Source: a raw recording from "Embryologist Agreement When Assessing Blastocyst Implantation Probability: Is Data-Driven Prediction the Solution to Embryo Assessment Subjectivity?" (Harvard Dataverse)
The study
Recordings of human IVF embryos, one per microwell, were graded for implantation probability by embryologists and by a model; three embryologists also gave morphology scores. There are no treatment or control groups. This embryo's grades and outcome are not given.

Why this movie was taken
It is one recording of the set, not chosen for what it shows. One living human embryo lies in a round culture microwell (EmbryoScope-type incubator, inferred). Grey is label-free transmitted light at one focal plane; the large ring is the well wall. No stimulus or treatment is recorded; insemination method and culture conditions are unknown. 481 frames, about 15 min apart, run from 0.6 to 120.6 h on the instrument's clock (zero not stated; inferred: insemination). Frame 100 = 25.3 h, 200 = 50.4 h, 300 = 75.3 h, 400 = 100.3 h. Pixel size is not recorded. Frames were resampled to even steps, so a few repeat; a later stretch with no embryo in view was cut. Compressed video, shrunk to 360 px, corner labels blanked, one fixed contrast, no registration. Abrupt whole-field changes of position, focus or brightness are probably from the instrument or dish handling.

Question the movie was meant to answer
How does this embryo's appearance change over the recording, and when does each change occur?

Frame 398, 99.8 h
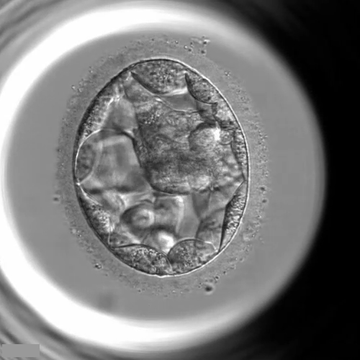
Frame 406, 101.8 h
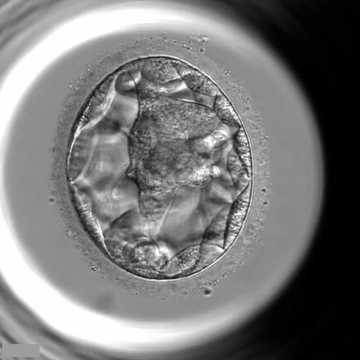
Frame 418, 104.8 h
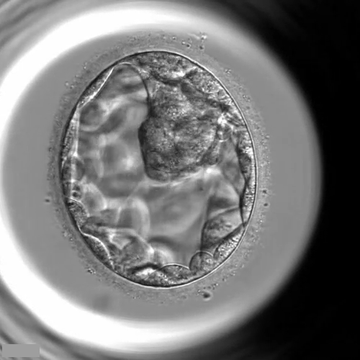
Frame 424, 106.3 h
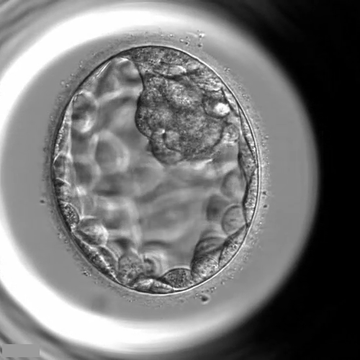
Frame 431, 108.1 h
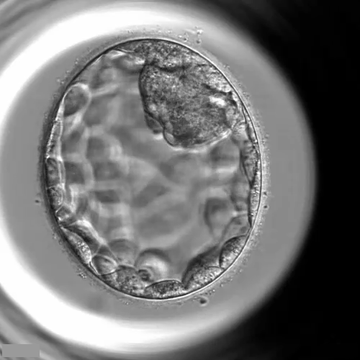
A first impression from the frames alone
The zona recoils only partly: it stays wider, thinner and less oval than it began, so part of its deformation looks permanent. Seen: at 117.6 and 118.6 h, when the embryo no longer fills the zona, the coat's outer width is still about a fifth larger than at 0.6 h (roughly 260 against 220 contact-sheet pixels). Its wall is far thinner and its inner outline less elongated. It barely shrinks between 117.6 and 118.6 h, so slow recoil does not obviously finish the job. Inference: the zona behaves as elastic plus a permanent part, through plastic flow, fibre rearrangement, or enzymatic thinning. The notes stress only the elastic recoil. The collapse acts as an accidental unloading test on an intact human zona.

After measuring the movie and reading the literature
Stretched egg coat springs back only partly
In both of the two embryo collapses that could be measured, the stretched outer coat sprang back only partly and was still wider and thinner than at the start for the roughly half to one hour before the embryo refilled it; whether the leftover stretch is permanent was not shown.

First, what could not be tested: whether the deformation is permanent. The coat was unloaded for only about an hour, its depth is unseen, and some measures were still shrinking. What holds is narrower: in 2 of 2 measurable collapses, in 2 of 4 movies, the coat had not returned to its starting size before the embryo refilled it.

The blastocyst expands inside its glycoprotein coat, the zona pellucida, stretching and thinning it. In the main movie the embryo collapses between frames 467 and 469 (117.1-117.6 h), which unloads the coat. Outer diameter goes 225, 296, then 261-258 px; inner 174, 286, 236; wall 26, 5, 11. Three chords between surface specks keep 13-19% of excess after peaks of 29-39%. About half is recovered; the outer excess is nearer 15% than a fifth, and the inner outline is less oval. The wall was slack: it folded inward.

EJDF_920 repeats the thin wall (31, 10, 16 px) and wide inner outline (170, 245, 209 px). Its outer size is less clear: 3% residual by contour, 7-8% by one chord, and that chord crept from 191.5 to 186.5 px over 1.5 h. TDEI_566, which barely expands, shows little thinning by eye. OITB_401 is not testable.

Could imaging produce it? Hand-read edges (1-2 px) are far too small an error. But one focal plane cannot exclude that a slack coat flattened and so looked wider; that would not readily explain the thin wall. Focus changed at two specks, one peak speck is uncertain, and a short speck pair showed no local stretch, though it is too short to resolve one.

The cause is inferred. A network that yields slowly and loses fluid fits, and mechanical tests of oocytes describe both. Loss of material is not excluded: both unloaded coats have about 36% less apparent volume than at the start, and the partial return on unloading is within about 1.5 times the error. Material outside both coats hints at a breach.

The result is mostly expected. Shed pig zonae are already described as thin and stretched, and thinning with expansion is measured in thousands of human blastocysts. The dataset record does not mention it, and its paper was not available. What I did not find in print is one human coat measured before, at peak and after unloading. The decisive test is many collapses, some lasting hours, with focal stacks.

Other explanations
1. Slow recoil that would finish over hours (about 40%; overlaps the best explanation, differing only on permanence). For: short unloading window; continued small shrinkage in EJDF and on right-bottom in main. Against: left-bottom in main did not shrink. Not excluded.

2. Loss of coat material by enzymes (about 30% as a contributor). For: apparent shell volume, assuming a sphere, is 3.24, 2.57, 1.36, 2.09 million cubic px (f300, 418, 466, 473) and in EJDF 4.03, 2.03, 2.56; both unloaded coats are about 36% short; blebs or debris outside the coat before or during collapse suggest, but do not prove, a local breach. Against: TDEI shows no thinning with time alone. The apparent return of volume on unloading is only about 1.5 times the reading error in each embryo, so it does not argue against loss. Fluid loss would give the same deficit.

3. Slack coat flattening in depth (about 25% as a contributor to outer width). A coat that sags onto the well floor would look wider in one focal plane without being stretched. Not testable here. It does not readily explain a wall at 40-50% of its original thickness.

4. Coat propped open by trapped fluid or by contact with the embryo (about 20% partial). For: the embryo touches the top and right in main and left and bottom in EJDF. Against: inward fold in main, free bottom arc equally thin.

5. Focus change or reading error as the whole cause (under 10%): focus did change at two specks, but a 15 px difference in wall and 30-60 px in diameters far exceed 1-2 px.

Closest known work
Nearest: PMC4412630 (opened, passages): pig zonae left after hatching are described as thin, stretched, ruptured and empty, collected at 150-300 um. Same: an emptied coat stays stretched and thin. Differs: pig, parthenogenetic, ruptured, no before/after measure of one coat. What is left as new: before, peak and unloaded sizes of the same human coat, in 2 embryos.
- PMC7979617 (opened, passages): visco- and poroelastic oocyte zona, fast fluid outflow and slow inelastic weakening. Differs: 300 s compression tests on oocytes, not blastocyst expansion.
- PMC11595650 (opened, passages): zona thinning during human blastocyst expansion, n=2184. Differs: passages read give no thickness after collapse.
- PMC12985992 (opened, passages): zona thinning to 120 h and hatching; none of the words collapse, elastic, irreversible, recoil or plastic found.
- PMC10136587 (not opened, abstract only): viscoelastic zona of oocytes.

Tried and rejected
- Permanent deformation: not supported as stated; window about 1 h at most, and EJDF and one main chord were still shrinking slightly.
- Volume return on unloading as evidence against material loss: withdrawn, within about 1.5 times the reading error.
- Residual growing with stretch: n=2 only, and EJDF's contour and chord disagree (3% against 7-8%).
- Top-bottom chord: top specks not identifiable against the bright well edge.
- OITB_401 as a third case: no clear collapse, coat cut off.
- Separation of the two neighbouring right specks: about 12-13 px before and after by eye, i.e. no local stretch visible, against the +13-19% on long chords; at 1 px reading error this short pair cannot resolve the difference.
- Topic searches for blastocyst mechanics gave nothing of direct use; the last search was refused as the quota was spent.

